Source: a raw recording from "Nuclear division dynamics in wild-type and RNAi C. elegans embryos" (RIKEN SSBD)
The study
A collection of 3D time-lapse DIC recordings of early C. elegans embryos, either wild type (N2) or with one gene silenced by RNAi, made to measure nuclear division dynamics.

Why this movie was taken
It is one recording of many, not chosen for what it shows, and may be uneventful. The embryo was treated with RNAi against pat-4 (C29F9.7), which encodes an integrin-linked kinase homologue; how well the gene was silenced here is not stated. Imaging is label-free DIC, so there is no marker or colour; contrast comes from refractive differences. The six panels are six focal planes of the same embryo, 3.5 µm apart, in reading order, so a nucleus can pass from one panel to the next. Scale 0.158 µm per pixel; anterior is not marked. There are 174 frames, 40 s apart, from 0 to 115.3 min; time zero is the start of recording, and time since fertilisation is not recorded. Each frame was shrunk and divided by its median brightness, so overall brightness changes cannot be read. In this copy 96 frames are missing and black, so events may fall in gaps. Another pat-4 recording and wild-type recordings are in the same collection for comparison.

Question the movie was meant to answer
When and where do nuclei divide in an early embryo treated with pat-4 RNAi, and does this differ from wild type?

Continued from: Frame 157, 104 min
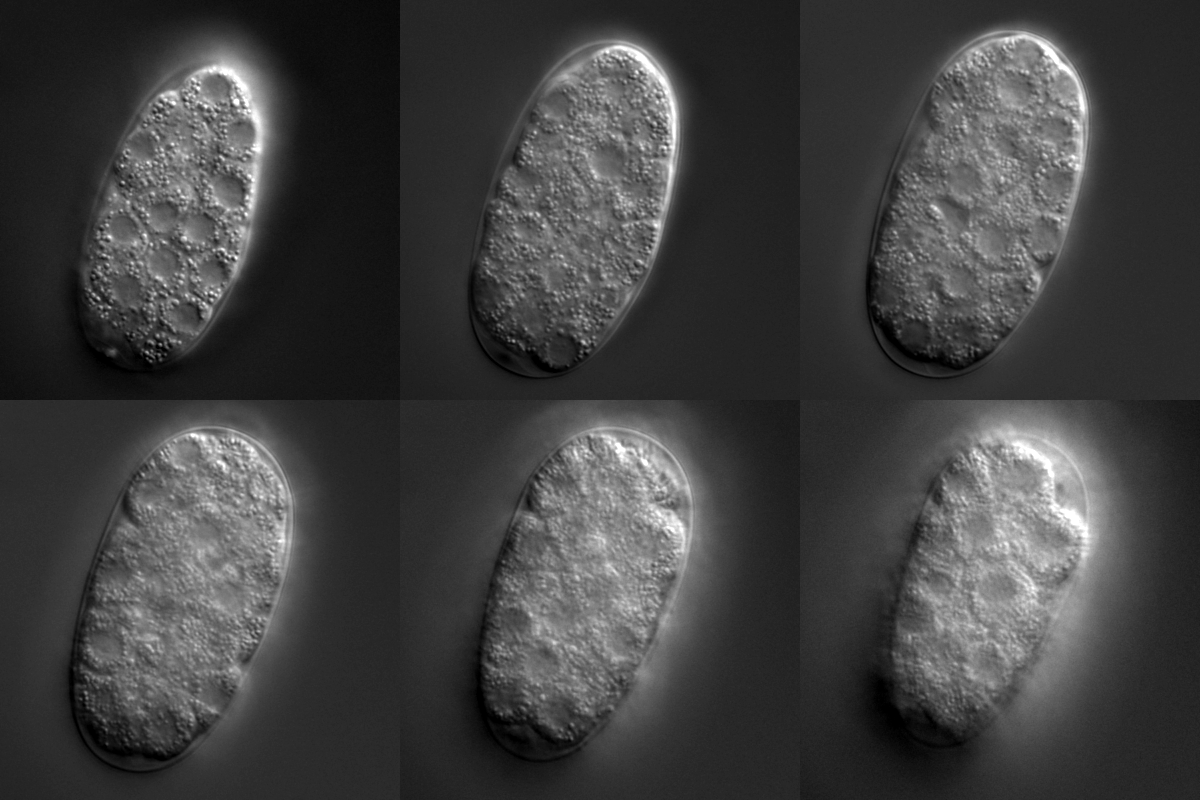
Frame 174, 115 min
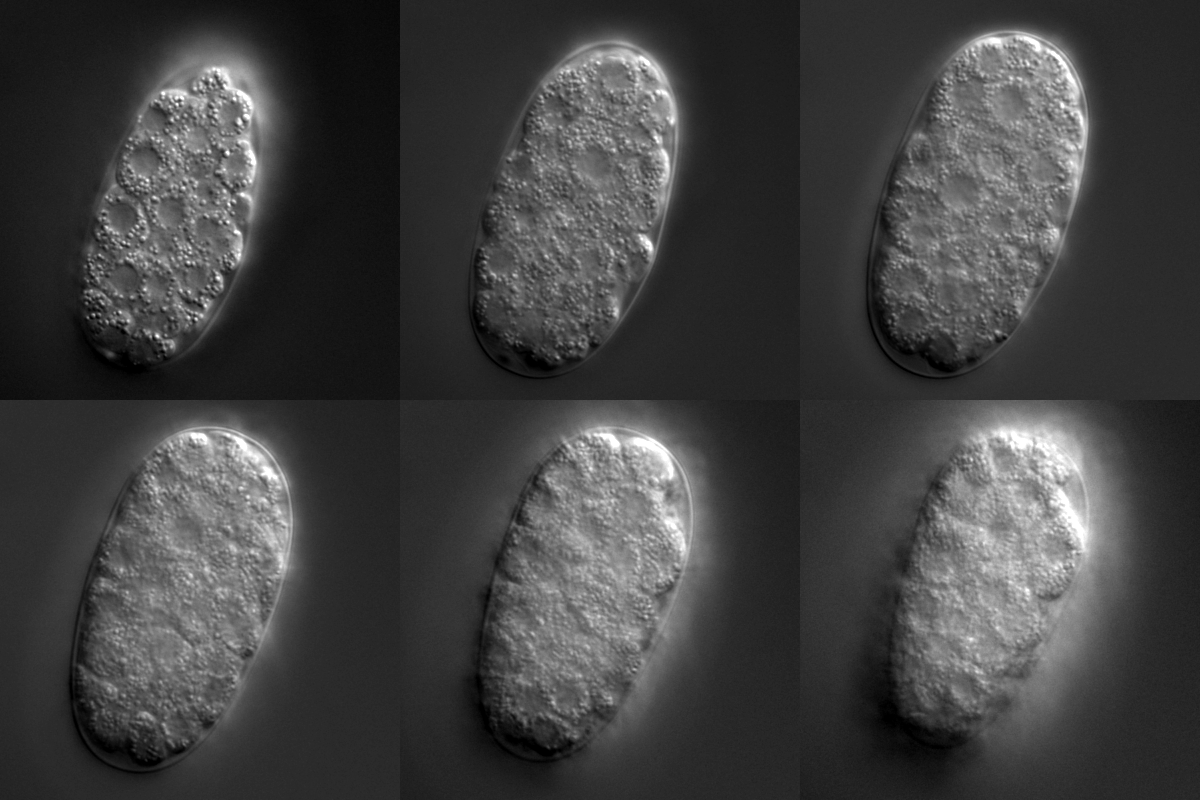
Deep dorsal-posterior cells, probably of the C lineage, divide first, and the AB lineage then enters another round. The lobed deep cells at 104 min were rounding before mitosis: by 108 min they bulge more strongly, and a neighbour with a large crisp nucleus has lost it and domed up. By 113–115 min smaller cells occupy that region. This comes about 27 min after C's daughters divided, so it fits the next C division better than an early start of the AB round.

Shallow nuclei are still mostly crisp at 108 min. By 113 min clefts scallop the surface and several nuclei have faded, so the AB cells there are rounding or dividing about 25 min or slightly more after their previous round; sisters cannot be traced, and the round is unfinished at the end.

The interior nuclei in the middle planes persist, two of them in the posterior position where an E daughter probably divided, so E granddaughters are probably in interphase. The wedge-shaped space fades from its first plane but is still visible one plane deeper at 113 min, narrowing by 115 min.

The recording ends without a clear pat-4 division defect. Knockdown strength is unknown, and PAT-4's known muscle-attachment role comes later.

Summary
The early *C. elegans* embryo cleaves inside a fixed shell, so its cells multiply and shrink without growth of the whole. Polarity makes sister cells unequal in size and cycle timing, and contacts between them then guide fate. The zygote was near or in mitosis at 0 min and had formed AB and P1 by 6 min. AB cleaved at about 17 min and P1 soon after, giving a normal four-cell diamond by 19 min. ABa and ABp divided around 30 min, EMS at 33–35 min, and P2 probably by 38 min. Later AB rounds fell at 41–45, 58–61, about 83–89 and probably from about 109 min, the last still unfinished. MS divided at 48–51 min, E at 50–52 and C at about 54–58. MSa and MSp divided at 70–71 min and C's daughters probably at 77–80 min. Between about 71 and 85 min the two E daughters moved from near the ventral surface into the interior, which is the start of gastrulation, and probably divided there at 91–94 min. Cells rounded and opened clefts around division, then flattened together again, ending as an embryo of many small cells.

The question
The movie answers much of it. It shows where and approximately when nuclei divide: unequal first cleavage (by 6 min), AB before P1 (17–19 min), near-synchronous AB daughters (30 min), then EMS and P2 (33–38 min). After 45 min the AB rounds are clear as groups, and MS, E and C and their daughters can be followed with fair confidence, but most later AB sisters and P3's division cannot. Order and geometry match wild type. Two wild-type embryos of the same collection give similar timing: from AB's cleavage to the fourth AB round takes 41–44 min here and about 41–45 min in them, and in one of them large interior nuclei, probably the E daughters', also disappear at about 93–95 min. No pat-4 division defect is seen. Delays of under about three minutes cannot be excluded, because gaps hide many anaphases and temperature and knockdown strength are not given.

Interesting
1. AB cycles lengthen from roughly 13 min to about 25 min. In wild type, cycle duration scales with cell volume and the lengthening is in the time between mitoses (PMC4309120), so shrinking cells and a changing nuclear-to-cell volume ratio could explain it; replication checkpoint activity could contribute. I am fairly confident of the lengthening. Histone-GFP lineage tracing, with and without *chk-1* RNAi, would test this.

2. The AB-daughter divisions are skewed at 30–33 min, with the deep ABp daughter more anterior. In wild type, chiral cortical flows skew these two cells by about 20° and set left-right handedness (PMC7394549). Confidence is moderate because stack orientation is unverified. Imaging cortical myosin flow in stacks of known orientation would test it.

3. The E daughters' nuclei move from about 7 and 9 to about 14 µm from the surface between 71 and 85 min, staying in interphase while AB, MS and C descendants divide, and then probably divide after about 40 min, as in wild type (PMC4152275). Confidence in the movement is good; identity rests on tracing across short gaps. The interior wedge-shaped space at 94–113 min may be a cavity left by rearranging cells. An *end-3* or *end-1* reporter with membrane and myosin markers would confirm identity and show any apical constriction.

